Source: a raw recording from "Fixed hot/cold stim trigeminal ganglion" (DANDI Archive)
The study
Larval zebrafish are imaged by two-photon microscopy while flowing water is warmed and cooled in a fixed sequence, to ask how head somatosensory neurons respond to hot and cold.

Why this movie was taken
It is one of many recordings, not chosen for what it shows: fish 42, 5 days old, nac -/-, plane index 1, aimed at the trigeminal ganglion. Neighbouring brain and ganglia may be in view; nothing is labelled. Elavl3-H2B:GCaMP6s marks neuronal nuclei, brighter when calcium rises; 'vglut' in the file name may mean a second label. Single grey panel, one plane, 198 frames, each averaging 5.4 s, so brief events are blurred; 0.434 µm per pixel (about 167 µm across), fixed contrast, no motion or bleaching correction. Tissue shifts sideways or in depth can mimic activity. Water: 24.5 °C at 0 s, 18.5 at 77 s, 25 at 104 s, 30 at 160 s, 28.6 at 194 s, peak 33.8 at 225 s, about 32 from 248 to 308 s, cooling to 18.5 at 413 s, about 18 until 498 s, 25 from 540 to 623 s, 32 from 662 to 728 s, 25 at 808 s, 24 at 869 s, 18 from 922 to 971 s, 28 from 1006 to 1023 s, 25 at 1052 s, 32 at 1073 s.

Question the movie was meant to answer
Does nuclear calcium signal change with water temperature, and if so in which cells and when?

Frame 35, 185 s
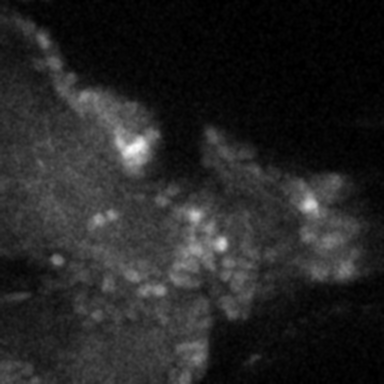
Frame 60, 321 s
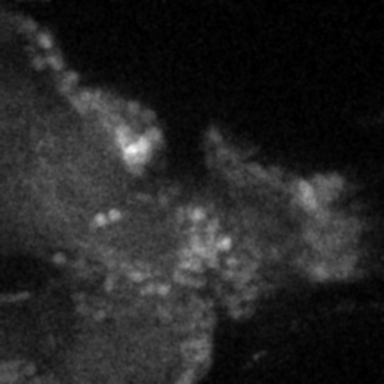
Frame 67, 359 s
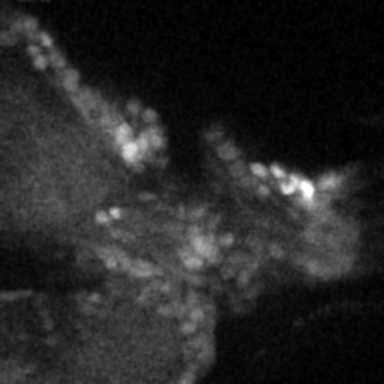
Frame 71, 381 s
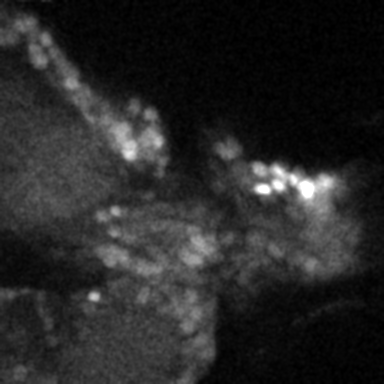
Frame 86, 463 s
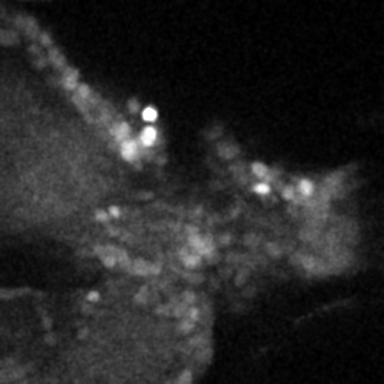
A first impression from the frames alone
Warm-active ganglion neurons switch on and off together, with silence during sustained warmth. Frames: the cluster is dim at 643 s, about eight nuclei are bright at 648 s, and it is dim again at 670 s although the water stays near 32 °C. Shared flashes are noted at 158, 218, 229 and 251 s, and the cluster is bright at 1073 s. Established knowledge: peripheral heat receptors can adapt, but independent endings would be expected to differ in threshold and decay. Inference: near-simultaneous onset and loss suggest a common trigger, such as a swim evoked by warmth exciting many mechanosensitive endings, electrical or paracrine coupling, or efferent modulation. A shared sharp thermal threshold remains possible.

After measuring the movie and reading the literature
Head sensory neurons flash together, trigger unknown
A patch of head sensory neurons in a young zebrafish lights up together for a few seconds, mostly while the water is warming or warm, but the temperature at which this happens differs from run to run, and whether the trigger is the fish's own movement or warmth itself could not be settled in this recording.

What cannot be tested comes first: there is no tail tracking, paralysis or unaveraged data, so the trigger of these flashes is inferred, and the best available test of the movement idea fails in the movie in question.

The flashes are real. In fish 42, plane 1, neurons at the lower right of the ganglion region brighten within one 5.4 s frame and are back near baseline one or two frames later, at 158, 207-218, 229, 251, 648-654 and 1073 s. Of seven cells picked at 648 s, 7, 6, 7, 6, 5 and 7 exceed noise at frames 30, 40, 41, 43, 47 and 198. Averaging can hide onset differences of up to 5.4 s, and blur may inflate the cell count, but neither would create the flash. A focus slip is unlikely.

The description needs trimming. The cell mix changes between flashes (pattern correlation 0.31-0.98), a weaker rise involves 5 of 7 cells at 19 °C during cooling, and planes 0 and 2 of the same fish flash on the 32 °C plateau.

Warmth matters in fish 42: 31 of 37 onsets fall above 27 °C, which fills 38 % of the time. Plane 1 alone looks like a threshold near 30 °C. Other runs of the protocol do not: plane 2 flashes at 26.1, 28.6, 30.3 and 31.6-31.9 °C, plane 0 at 24.4, 25.3 and 28.7 °C. In fish 80 the large shared flashes come during cooling or at 25 °C. Plane 5 and fish 98 show none comparable.

Does movement mark the flashes? In plane 0, 8 of 14 onsets, and in fish 80, 5 of 8, lie above the 90th percentile of tissue displacement, and exceed nearby frames (p=0.021, 0.005). In planes 1 and 2 only 1 of 12 and 1 of 11 do, with no excess over nearby frames (p=0.42, 0.57). Most large shifts in fish 42 carry no flash.

My commitment is therefore modest: for the main movie, a movement that excites many touch-type afferents, 40 %; quickly adapting warm receptors, 32 %; common internal drive, 18 %. Seen: shared flashes in 2 of 3 fish, with temperatures that vary between runs. Untested: cause, cell identity (trigeminal or anterior lateral line) and true simultaneity. The nearest paper opened, PMC10423815, reports strong spontaneous trigeminal transients of unknown source in paralysed larvae; the sharing between cells is what is left as new. No source paper was found, and the record does not mention the effect. Tail tracking and repetition under paralysis would decide it.

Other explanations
1. Phasic, quickly adapting warming or heat afferents, 32 %. For: onsets above 27 °C are 10 of 14, 11 of 12 and 10 of 11 in planes 0, 1, 2 (38 % of the time; circular-shift p 0.07, 0.01, 0.035). In plane 1 the first flash of each full ramp comes near 30 °C (29.7, 29.6, and between 30.0 and 31.8), with none at 28.5 °C, as a threshold would give. Against: with each run's own temperatures, plane 2 flashes at 30.3, 31.6-31.9, 26.1 and 28.6 °C and plane 0 at 24.4, 28.7 and 25.3 °C, and flashes recur on the plateau. The planes may hold different cells, so differing thresholds are not fully excluded. Fish 80 flashes while cooling.
2. Common internal drive (efferent or dopaminergic input, or coupling), 18 %. For: lack of a displacement link in planes 1 and 2; strong spontaneous trigeminal transients in paralysed larvae (PMC10423815). Against: varying cell mix argues against rigid coupling; displacement link in plane 0 and fish 80.
3. Depth excursion or motion artefact, 5 % in fish 42. For: the largest shift in plane 1 (1.5 px) is at frame 120. Against: own-plane match unchanged, no equally bright resting cells in planes 0 and 2. In fish 80 shifts of 2-3 px could add focus changes, so it is less safe there.
4. External disturbance (flow surge, bubble), 5 %. Not excluded; timing varies between runs.

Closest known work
NEAREST, PMC10423815 (opened): larval zebrafish trigeminal and anterior lateral line neurons, two-photon GCaMP6s. Same: strong spontaneous transients in many trigeminal recordings, source unclear, intrinsic or efferent (dopaminergic) drive proposed; touch-responsive subtypes; ganglia close together. Differs: fish paralysed, no temperature series; passages read do not describe multi-cell shared flashes. Left as new: several ganglion cells flashing within one 5.4 s frame, mostly in warmth in one fish, at temperatures that vary between runs.
PMC5499942 (opened): mechanosensory feedback during locomotion raises motor output; silencing isl2b neurons, trigeminal included, slows swimming. Differs: passages read do not image trigeminal cells.
PMC6947483 (opened): motor efference copy suppresses posterior lateral line hair cells of one polarity. Differs: inhibitory, other ganglion.
PMC12633415 (opened): trpa1b trigeminal neurons respond to heat above 37 °C. Differs: hotter; no shared brief flashes in passages read.
PMC5868122 (abstract only): dopaminergic projections to peripheral sense organs; supports the efferent rival.
PMC5985529, Haesemeyer 2018, heat-evoked swimming: not in the open collection, known only as a citation.

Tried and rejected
Focus slip: unlikely for fish 42 by template matching. One fixed temperature threshold: fits plane 1 alone, not planes 0 and 2 with their own temperatures. Unit-like cluster firing: rejected, the cell mix varies. Strict plateau silence: rejected. Movement as cause of the main movie's flashes: NOT shown; count and local-contrast tests came out against it in planes 1 and 2, which lowered my first estimate of 55 % to 40 %. The circular-shift test of onsets against displacement had already been weak there (p 0.052 and 0.103; plane 0 0.005, fish 80 0.005). Onsets in fish 80 are not warm-enriched (4 of 8) and favour cooling (6 of 8, p=0.025). In plane 0 onsets favour the plateau (5 of 14, p=0.01) as well as ramps (8 of 14, p=0.02). The fast signal fall is not used as evidence, since no decay constant was found in print. A check crashed and was rerun as a check. The pooled Fisher value in a check is not relied on: three planes come from one fish. Checks used plane-1 temperatures for planes 0 and 2 (a check and the enrichment in a check for fish 80 too); a check repeated the counts with each run's own temperatures and they did not change.

